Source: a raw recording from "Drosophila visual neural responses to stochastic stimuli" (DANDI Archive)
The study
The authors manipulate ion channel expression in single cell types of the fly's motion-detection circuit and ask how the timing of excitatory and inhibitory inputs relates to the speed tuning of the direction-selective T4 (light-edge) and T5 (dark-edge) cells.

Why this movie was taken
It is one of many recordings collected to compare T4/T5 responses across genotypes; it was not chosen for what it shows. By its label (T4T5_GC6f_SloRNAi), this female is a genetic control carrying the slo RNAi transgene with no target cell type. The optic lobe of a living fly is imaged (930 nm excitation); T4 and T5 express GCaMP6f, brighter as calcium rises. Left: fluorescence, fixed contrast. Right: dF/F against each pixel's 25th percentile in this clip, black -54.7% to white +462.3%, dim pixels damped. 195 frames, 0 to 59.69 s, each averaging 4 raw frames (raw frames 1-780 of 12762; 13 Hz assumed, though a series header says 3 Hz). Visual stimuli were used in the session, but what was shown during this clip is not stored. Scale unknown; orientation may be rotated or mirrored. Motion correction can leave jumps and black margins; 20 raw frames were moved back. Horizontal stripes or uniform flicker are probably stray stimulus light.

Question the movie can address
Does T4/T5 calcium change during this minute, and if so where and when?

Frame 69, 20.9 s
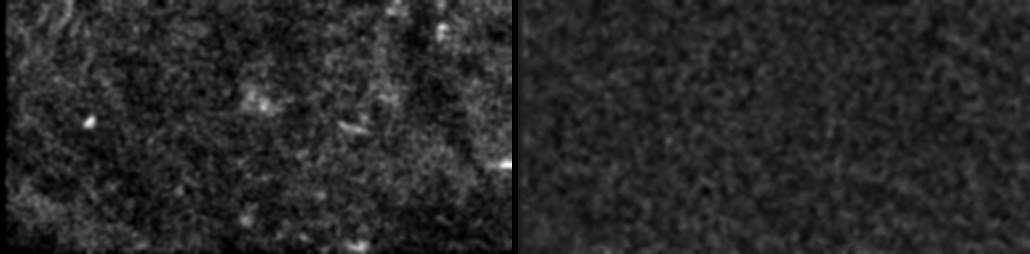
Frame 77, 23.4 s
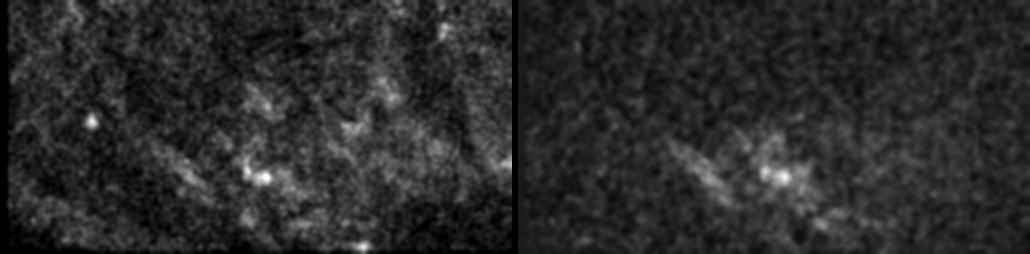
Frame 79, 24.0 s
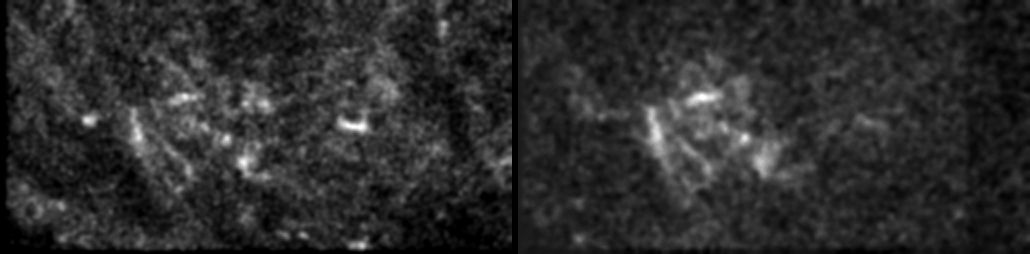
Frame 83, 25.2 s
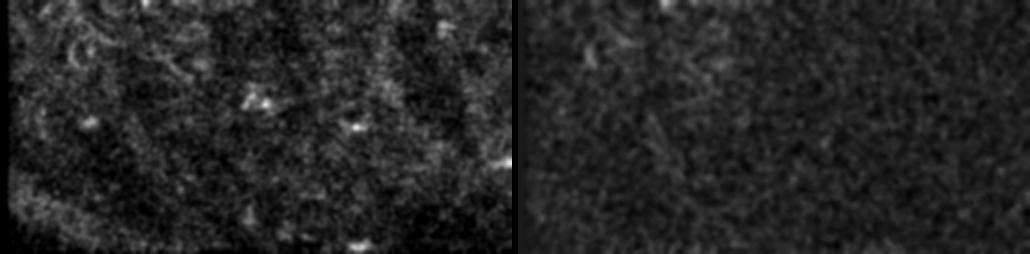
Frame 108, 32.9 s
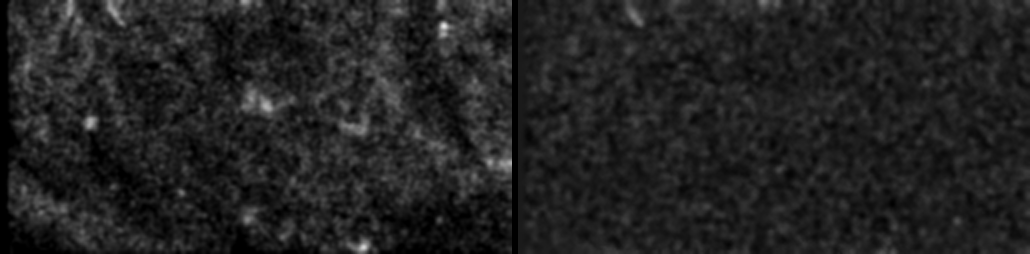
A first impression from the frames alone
The side processes come first in the light-type sweep but last in the dark-type sweep, although the main cluster travels the same way in both. Seen: at 9.2-10.5 s and 57.5-58.2 s a curved process and a short process below it brighten before the central cluster starts inward from the lower border. In the reversed third burst they come late (36.3-39.1 s), as retinotopy predicts. In the second burst the cluster again runs from lower border to centre to upper border, yet processes at what look like the same positions respond after it (25.5-25.8 s). One edge crossing one map in one direction should not put the same site first in one polarity and last in the other. Inference: co-located T4 and T5 neurites with different receptive fields may share this site; the second edge may have had a different angle; or this may be a delayed, offset-like response as the screen finishes darkening. My notes read it only as a part of space reached last, which does not fit the first burst.

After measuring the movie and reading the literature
Side fibres fire early for light, late for dark
In one of six flies, two thin fibre-like structures beside the main mapped region of the motion-vision centre lit up before it when a bright edge swept past and after it when a dark edge apparently swept the same way, perhaps because fibres from bright-edge and dark-edge cells watching different places lie together there.

The tests that would settle the cause, namely receptive-field maps, T4/T5 labels, the stimulus log and later cycles, could not be run. What follows is one fly's timing and an inferred mechanism.

A T4 cell reports a bright edge and a T5 cell a dark one. Their terminals in the lobula plate lie on shared maps of visual space, so an edge should light places up in the same order whichever its brightness. The first reader noticed two thin processes that break this rule. They do, in 1 of 6 flies.

In the first, light sweep the loop-shaped process and the short process below it peak about 7 frames (2.2 s) before the central population. In the second, dark sweep they peak 6 frames after it. In the third (light, reversed) they follow by 10-12 frames; in the fourth (dark, reversed) they lead by 4. The fifth burst repeats the early light response. A third site, the corner patch, is silent in burst four. Averaging four raw frames cannot produce such shifts, though it can blend neighbouring fibres. The two loop limbs are indeed weighted differently between bursts, and the short process fits better after a small shift, so "same site" means overlapping, not identical.

The obvious escape is that the dark edge moved another way. The stimulus is not stored, but the cells report it. Central pixels that prefer light sweep one to three also prefer dark sweep two to four: r = 0.71 here and 0.49-0.74 in four other flies, though only marginal (0.25) in the fifth. Matched pixels give travel angles within 18 degrees in main and those four, with weak fits in other4. Paired sweeps therefore probably shared a direction. A delayed offset response fails because the sites lead in the second dark sweep. What remains is that light- and dark-driven activity at these sites belongs to cells looking at different places.

That is less strange than it sounds. The processes are thin, and the loop has little direction preference, as a bundle of mixed subtypes would. EM of the second optic chiasm shows T4 fibres in bundles and T5 fibres in sheets, with neighbours' fibres sometimes several bundles or sheets apart (PMC6797552). Retinotopy holds at terminals; a passing fibre need not respect it. The reader's first inference, co-located T4 and T5 neurites with different receptive fields, is the likeliest (about 65%); the offset idea is poorly supported, and a differing angle is not fully excluded.

Against it: no clear repeat in 5 other recordings, though views differ, and no left-wide reversal in bursts three and four. The source paper's text was unavailable; its abstract does not touch this. I found no functional report, but known anatomy makes it unsurprising.

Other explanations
1. Entirely different processes that only look co-located (about 15%, shading into the best explanation). For: the loop limbs are weighted differently between b1/b5 and b2-b4, and the short process fits better after a 3-5 px shift. Against: the left limb alone responds in all five bursts; landmark shifts are under 1 px.

2. Dark edge at a different angle or reversed (about 12%). For: the unmatched central gradient differs by about 36 deg; orthogonal axes would explain any latency order; other5's direction agreement is marginal. Against: direction indices agree across polarities in main and four other flies, and matched-pixel angles differ by 0-18 deg in those five. A tilt confined to the far field is not excluded.

3. Delayed or offset-like response as the screen finishes darkening (about 4%). Against: in dark burst 4 the two sites peak 4 frames before the centre, and light burst 3 also gives a late response.

4. Motion-correction jump, averaging or noise (under 2%). Against: z 14-21 for the loop, a repeat in burst 5, and jumps (frames 39-40) that miss the side responses.

5. One cell population with different ON and OFF delays (under 2%). Against: the shift is about 13 frames (4 s) and changes sign with direction.

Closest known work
Nearest: PMC6797552 (opened), EM of the second optic chiasm. Same: T4 in bundles, T5 in sheets, fibres of neighbouring cells sometimes several bundles or sheets apart. Different: anatomy only, no activity or timing. Left as new: one functional example of polarity-dependent order at two fibre-like sites in one fly. Only medulla-lobula axons invert there; T4 and T5 axons do not cross, so this should not be called a chiasm inversion.

PMC8769539 (opened): ON and OFF edges; T4 and T5 terminals of a subtype share retinotopic tuning maps. It supports the shared-map premise for terminals; fibre tracts are not discussed in the passages read.

PMC13211874 (opened): identifies T4/T5 terminals by contrast, direction and response time; terminals only.

PMC5047565 (opened): T4/T5 terminals and diagonal motion; no polarity-dependent latency in the passages read.

PMC5582866, PMC6338461 and PMC12724164 were seen in search only and not opened.

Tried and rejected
Orthogonal or reversed dark-sweep direction was tested with cross-polarity direction indices and matched-pixel travel angles: not supported in main and four others, marginal in other5. My first latency map gave a 36 deg axis difference, which fell to 18 and 8 deg when the same pixels were compared. Offset or delay was rejected by burst 4. Drift was rejected by landmark registration. A search for early-light/late-dark pixels in every movie gave many patches, mostly at the dim right side and partly baseline decay; restricting it to the left side with per-burst baselines left strong sites only in main, and did not retest the right side. other5 has a different view and weak dark responses and was not used for matched angles. Not run: receptive-field mapping, later cycles, cell labelling (data not available here).

